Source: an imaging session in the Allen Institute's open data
# Inhibitory neurons in upper visual cortex follow a film at every depth, but running lifts mainly the shallow ones

When this mouse began to run, the inhibitory neurons in the top 150 µm of its primary visual cortex rose almost as one and stayed up until it stopped. Inhibitory neurons only 100 µm deeper stirred and then drifted most of the way back. Both sets followed the film on the screen about equally well. The same small column of cortex thus shaded from inhibitory cells dominated by the animal's state to others tied mostly to the scene.

Two cells fitted neither description. They were most active just after the mouse stopped, and they kept bursting for one to two minutes, long after their neighbours had settled.

## The circuit and the experiment

Cortical inhibitory neurons fall into five main families. In the standard account, parvalbumin (PV) cells inhibit the bodies of excitatory neurons, and somatostatin (SST) cells inhibit their dendrites. VIP cells mainly inhibit other inhibitory cells. Lamp5 cells, which include neurogliaform cells, are abundant in layer 1, the outermost layer. Sncg cells are a small family that includes cholecystokinin basket cells. Running and arousal affect these families differently (Bugeon et al., 2022, Nature).

This five-month-old male expressed the calcium indicator jGCaMP8s in inhibitory neurons generally, so the families were recorded together but cannot be told apart by their label. Eight stacked planes, each 400 µm wide and imaged about 11 times a second, contained 410 cell bodies. I call 210 of them upper (40–154 µm deep), 126 middle (174–226 µm) and 74 deep (249–286 µm). Even the deep cells probably lie within layer 2/3 or near its base.

The mouse had no task. It watched 26 minutes of film segments shown once each, then an 81-second film 20 times in a row, then 24 more minutes of once-only segments. It ran in 23 bouts, filling 24% of the session, at a typical 13 cm/s. It sat still through 15 of the 20 showings, which allows vision to be studied apart from running.

Allowing for a two-second opening blank that the logged film times omit, the cells responded 0.14 s after a change of segment in both halves of the session. Activity below is ΔF/F, the percentage change in a cell's fluorescence from its baseline, and differences are given in percentage points. The films themselves and pupil measurements were not available.

## 1. The effect of running falls steeply with depth

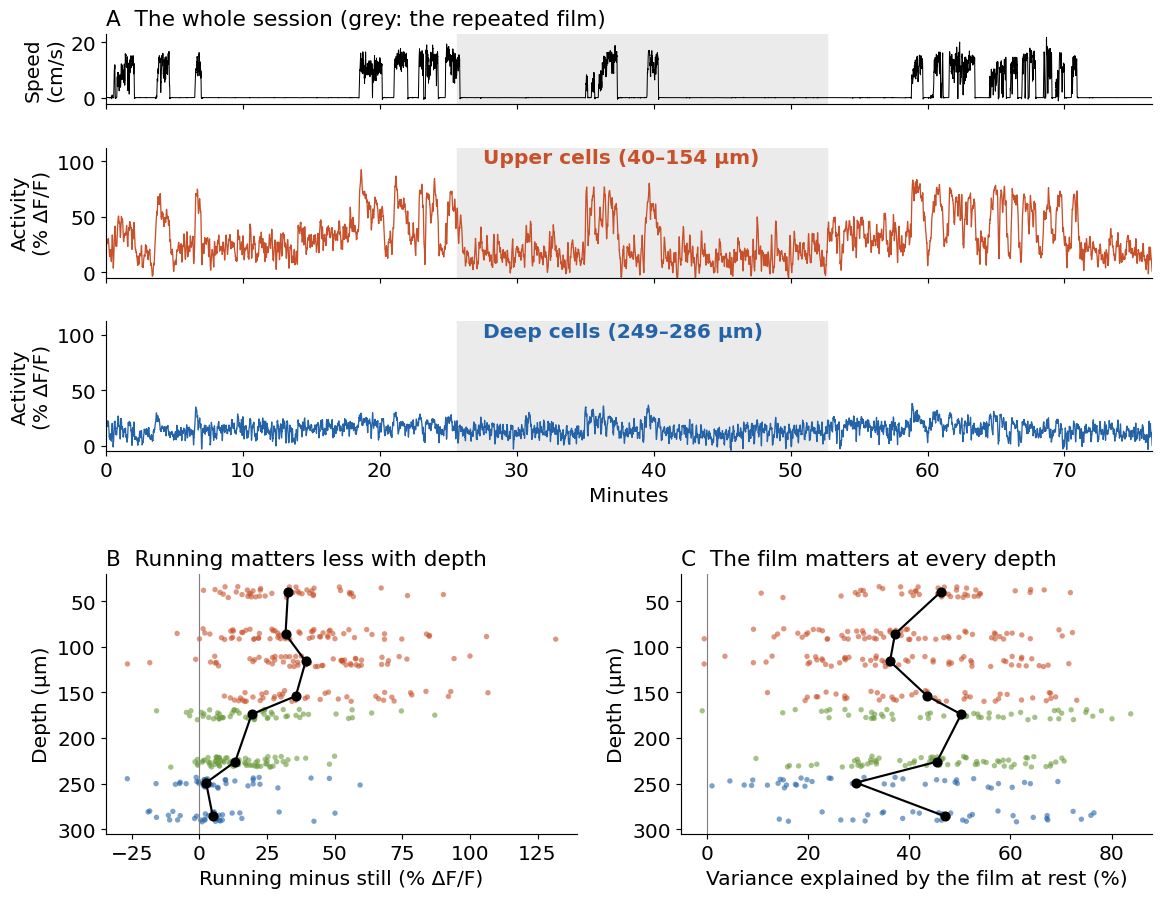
Running raised the median upper cell by 35 points, the median middle cell by 15 and the median deep cell by 3 (panels A and B; dots are cells, with middle cells in green, and black lines join medians). The increase exceeded chance, judged by sliding the running record in time, in 91% of upper, 83% of middle and 43% of deep cells. Individual cells kept their habits: their running effects in the two halves of the session correlated at 0.82.

Deep cells were not simply harder to see. Measured against each cell's own film-driven fluctuation (its standard deviation), the running effect was 2.9 times as large in upper cells and only 0.4 times as large in deep cells. The gradient held among the brightest cells, and when running and rest were compared at identical moments of the film. Its steepness does depend on subtracting the neuropil, the glow of surrounding fibres. Without that the two ratios were 3.2 and 1.1. The deep neuropil itself brightened with running, so the gradient describes cell bodies rather than all the inhibition at a given depth.

Fifteen cells, 13 of them deep, were significantly less active during running. I trust this less, because most showed little or no drop at the start of a bout and slow changes of focus could contribute.

The probable cause of the gradient is a changing mixture of cell types. VIP and Lamp5 cells are concentrated near the surface and are on average more active during running, and the subtypes most active in arousal express more excitatory acetylcholine receptors (Bugeon et al., 2022). PV cells above 300 µm respond to running weakly or even negatively in front of a grey screen (Dipoppa et al., 2018, Neuron), although running can raise PV activity during visual stimulation (Pakan et al., 2016, eLife). Upper cell bodies here were also smaller, about 12.7 µm across against 14.4 µm for deep ones, which fits a change of type without proving it.

## 2. Nearly every cell follows the film

In the resting mouse, the film explained a median 43% of the variance in a cell's activity, smoothed over about half a second, and more than 10% in 398 of the 410 cells. Depth made little difference: the medians were 41% in upper, 46% in middle and 41% in deep cells (panel C above). Removing everything a cell shared with its surrounding neuropil still left 33%.

Much of this response was common property. A single time course accounted for 32% of the repeatable signal, and five accounted for 68%. The film contained lulls in which inhibitory cells quietened almost everywhere. At one of them, 70 seconds in, 96% of cells were below their own average. Near neighbours were only slightly more alike in their film responses than cells over 300 µm apart (correlations of 0.22 and 0.17).

Even so, the cells differed enough to specify the scene. Their joint activity identified which of the 81 seconds was on screen in 98% of cases, on showings held out for testing. The likely explanation is that each inhibitory cell pools many excitatory inputs. It inherits the overall rise and fall of local activity, along with a smaller bias of its own.

## 3. Some cells track the scene, some lag behind it, and some go their own way

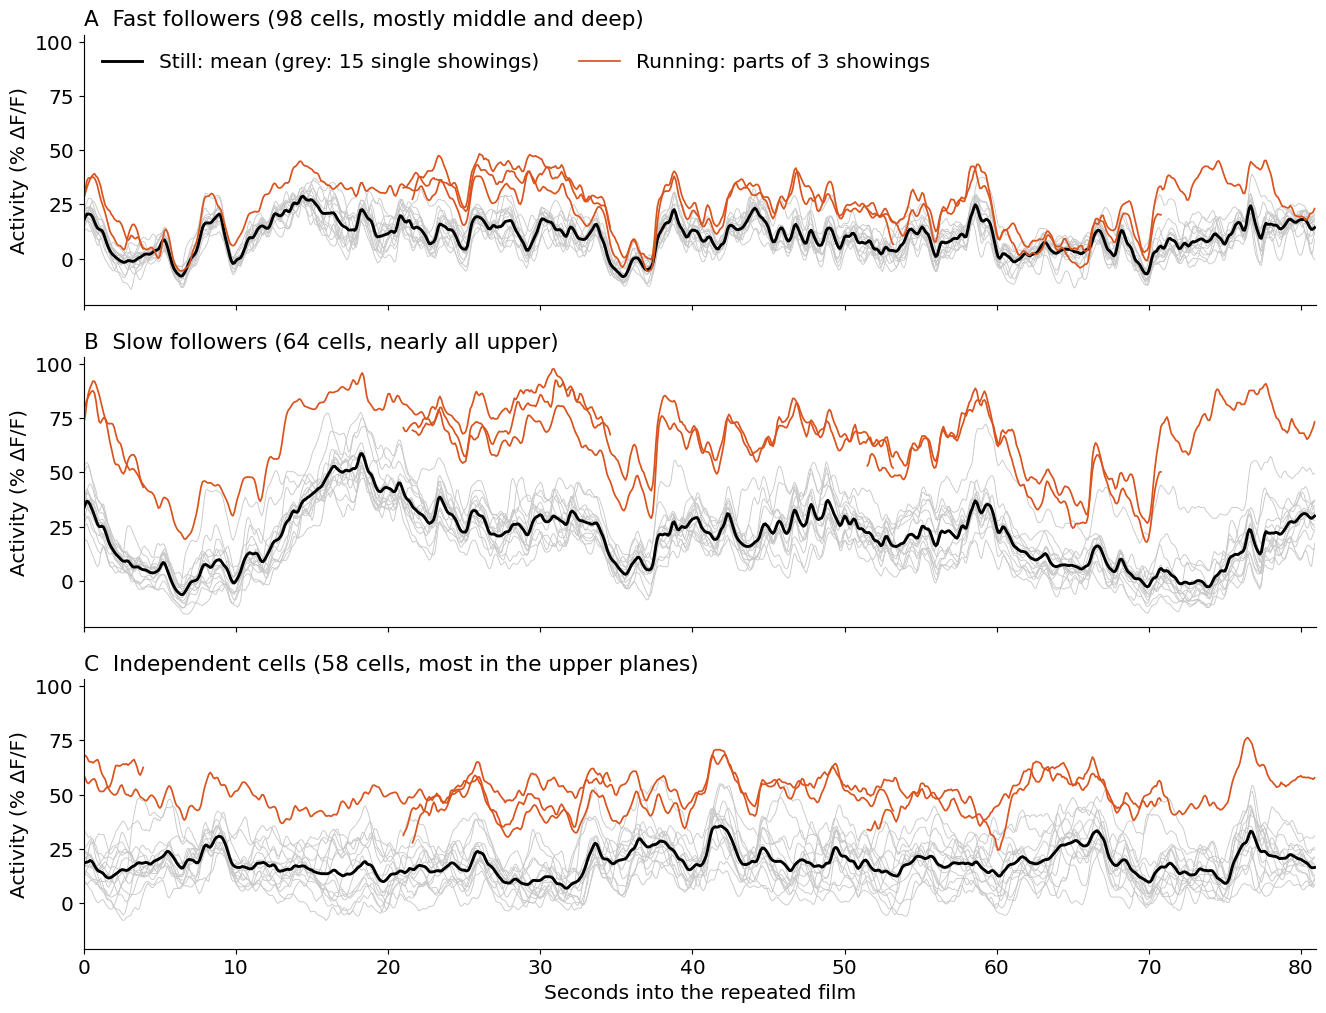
I sorted the cells into six groups by how they fluctuated together during the once-only segments, and then examined them during the repeated film. The groups shade into one another and should not be read as proven cell types. Three, holding just over half the cells, show the range of behaviour.

The 98 fast followers, two thirds of them middle or deep, rose and fell with each turn of the film. Their film response lost half its resemblance to itself within a median 1.2 seconds, a measure of how quickly it changed.

The 64 slow followers, 59 of them upper, took 3.2 seconds by the same measure. From ten seconds into the film they climbed for eight seconds to about 59% ΔF/F, peaking four seconds after the fast followers. They behaved roughly like a running average of the fast signal. Giving that signal a three-second memory improved its match to theirs from 0.66 to 0.87, though only from 0.64 to 0.70 in the once-only segments.

A cell loaded with indicator can look slow for purely chemical reasons, and the slow followers were bright. But the difference survived among cells of matched brightness (3.2 against 1.3 seconds). Moreover, both groups answered a change of segment with the same brisk transient, half risen in 0.1 seconds and half gone by about one second. Slow followers can therefore signal quickly. Yet even their fluctuations unrelated to the film were slow, so their long swells could reflect either prolonged firing or slow calcium handling.

The 58 independent cells had a repeatable average film response of their own (0.79 between alternate showings). It was unrelated to the average of all other cells (−0.02). It stayed up through the lulls at 6 and 36 seconds, although it dipped with the rest at 70.

My guess is that the deeper fast followers are rich in PV cells and the independent cells in VIP cells. VIP cells prefer weak, low-contrast stimuli (Millman et al., 2020, eLife), which could keep them active when the others fall quiet. The slow followers are harder to place. They made up about three in ten cells at 86–154 µm but only about one in seven at 40 µm, within layer 1, so they could be Lamp5 cells of layer 2 or a second set of VIP cells. Fast followers outnumbered them in layer 1, which has almost no PV cells, so that group must mix families.

## 4. Running lifts the film response more than it magnifies it

In the figure above, the orange running traces lie above the black resting traces and keep many of the same peaks. The median cell's film response was 1.08 times its resting size, with the middle half of cells between 0.86 and 1.31. Fluorescence may understate the magnification, which was about 1.3 for firing inferred from the same traces. The rise and fall shared by the whole population also grew, about 1.4-fold. A readout built on resting activity still identified the correct second 76% of the time during running.

The lift was thus not entirely uniform. Fast followers gained 14 points from running in the busier half of the film, when the population was most active, but only 7 in the quietest fifth. Slow followers gained 45 and 37. Independent cells gained about the same in both, 31 and 35. Across the population, 76% of cells gained more during busy passages. The average difference exceeded that from any time-shifted version of the film, although running speed was nearly the same in the two kinds of passage. These comparisons rest on just 161 seconds of running within four showings.

Running may reach inhibition by two routes. A direct modulatory drive would lift cells whatever the scene, as in the independent cells. An indirect drive, through stronger visual responses in excitatory neurons, would shrink when the film offers little, as in both kinds of follower. This agrees with earlier evidence that the effect of running on some interneurons depends on visual stimulation (Pakan et al., 2016). A single drive could look similar, however, if followers fall below their firing threshold in the lulls.

## 5. A run stirs upper and deep cells alike at first, but upper cells hold the state

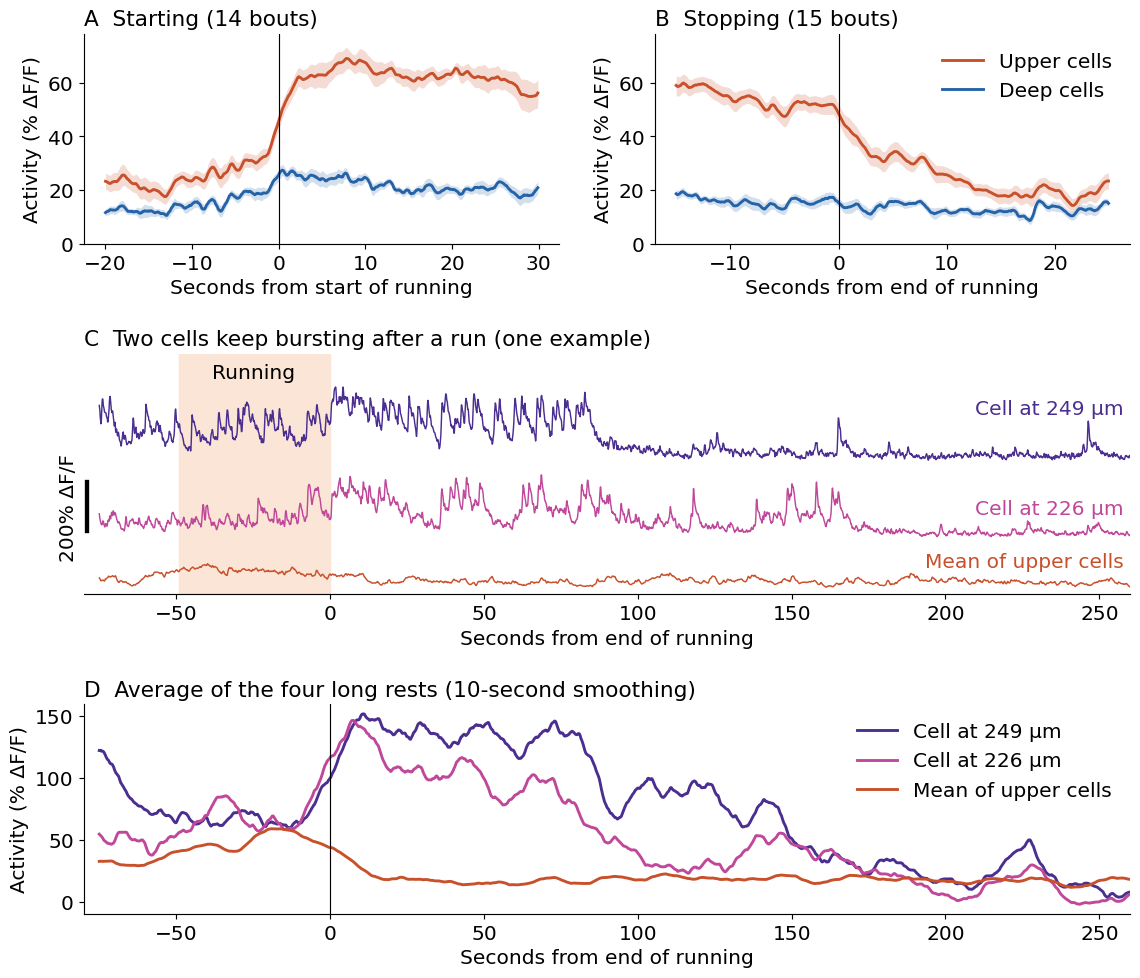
Upper and deep cells both began to rise before the wheel turned (panel A; shading is the standard error across bouts). Some starts were preceded by fidgeting, so I also examined the ten with a quiet wheel beforehand. Between 5 and 1.5 seconds before those starts, deep cells were already up by 4.6 points and upper cells by 4.1. Only the deep rise stood out from random still moments (p < 0.01), but the two did not differ from each other (p = 0.7), so neither depth can be said to lead. They parted as the run began: deep cells had by then made nearly half their eventual rise, and upper cells only a tenth.

Once the mouse was under way, both lost about the same amount. In 12 long bouts deep cells fell from 11 points above rest in the first seconds to 4 points at about 40 seconds, even though the mouse sped up. Upper cells fell from 43 to 35. That loss removed most of the deep response, which is part of why its average is so small, but left the upper plateau largely intact.

Upper cells cared more that a bout was in progress than how fast the legs moved. Within bouts their median correlation with speed was 0.11, and pauses of about a second cost them only 2 points. After the final step they fell halfway in about three seconds and reached their resting level in about 15 (panel B). A simple movement artefact would not be expected to outlast the movement in this way.

Two known signals have similar time courses. Noradrenaline and acetylcholine fibres in cortex both become active before walking. The noradrenaline signal then decays, while the acetylcholine signal persists and subsides slowly afterwards (Reimer et al., 2016, Nature Communications). A fading signal like the first might reach both depths, with a lasting one like the second acting mainly on upper cells. That is only a guess, since neither transmitter was measured here.

## 6. Two cells stay active for a minute or two after a run

One cell at 249 µm and one at 226 µm increased their activity at every one of 15 stops. No other cell did so in raw fluorescence. Both were already active during running, at about 70% ΔF/F, and in the 20 seconds after stopping they reached 138% and 131%. They then produced trains of large bursts (panels C and D above).

Averaged over the four rests that lasted more than five minutes, they took about 130 and 80 seconds to fall halfway. After three to five minutes they were down to 17% and 8%. The upper population showed no such tail. A third cell, at 174 µm, showed a weaker version.

Two cells picked from 410 could be a fluke. However, whichever three of the four long rests were used to choose, the same two came top, and both showed the effect in the remaining rest. They lay about 300 µm apart, so they were not one cell seen twice. Their raw fluorescence was nearly 50% higher early in a rest than late, while the surrounding neuropil differed by about 1%. Their slow fluctuations at rest correlated at 0.63, against 0.21 for a typical pair.

The film explained only 15% and 10% of their variance, but this was because their other fluctuations were so large. Their film-driven fluctuations, 27 and 16 points, exceeded the median cell's 11. These were unrelated to the population's response, and both peaked about 73 seconds into the film, when most cells were fairly quiet.

One candidate is the scarce Sncg family, whose cells are active in aroused states, are suppressed by gratings and code natural images least reliably (Bugeon et al., 2022). I would guess that the two cells receive a long-lasting arousal signal while being partly held down by other interneurons during the run. Stopping would then release them. They also burst at times far from any run, and faint tremors of the wheel were about twice as large early in a rest as late. They may therefore report a state such as quiet alertness, or small movements, that tend to follow running.

## 7. Repetition did not wear the cells down, but activity jumped when the film changed

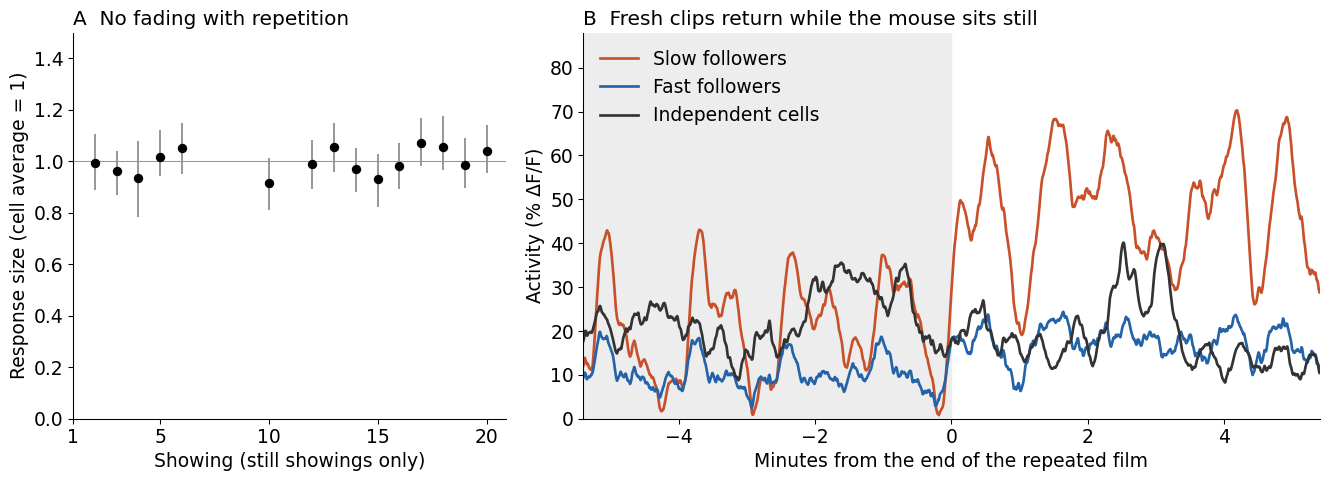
Twenty showings over 27 minutes produced no fading (panel A; median and middle half of cells). The median cell's response in the last five still showings was 1.04 times that in the first five, and only two cells lost half their response. The pattern across cells changed slightly. Neighbouring showings correlated at 0.48 and the most widely separated at 0.43, a decline that drifting focus could also produce.

When the once-only segments returned, the mouse stayed still for six more minutes, and the wheel was as quiet as before. Yet the slow followers jumped from 20% to 48% ΔF/F, comparing roughly five minutes on either side, and all 64 rose (panel B). That is nearly as much as the 33 points they gained from running over the session as a whole. Fast followers went from 10% to 18%, while the median independent cell did not change. For the upper cells this step of 16 points was the largest in any still period, although one of 12 points came midway through the opening segments.

It is tempting to call this a novelty response, since new images drive VIP cells more than familiar ones (Garrett et al., 2020, eLife). But familiarity built up within this session does not explain it. Slow followers were already low during the still part of the repeated film's first showing, at 16%, against 17% for the same passage later. They had not needed repetition to become quiet. Nor did fresh material always drive them so hard: at rest they averaged 32% in the opening segments and 26% in the last five minutes. A general awakening fits imperfectly too, because the independent cells, which responded strongly to running, ignored the change.

The simplest explanation for this single event is that the new segments contained more of whatever visual feature drives the slow followers. Some contribution from arousal remains possible, since both large steps were followed by running four to six minutes later. So does familiarity with the repeated film from an earlier day.

## What this session adds

In this one mouse, inhibitory cells within 300 µm of the cortical surface worked on several time scales at once. Fast followers tracked the scene from second to second. The calcium signal of slow followers trailed it, as if smoothed over about three seconds. The upper population as a whole held a plateau for the length of a run, and two rare cells carried on for a minute or more beyond it.

These are measurements of calcium in cell bodies, and they do not show what the excitatory neurons received. If the upper cells include many VIP cells, part of their rise would reduce inhibition elsewhere. Molecular identification of these same cells would test the guesses made here, above all which family the slow followers belong to and whether the two late-bursting cells are Sncg cells.

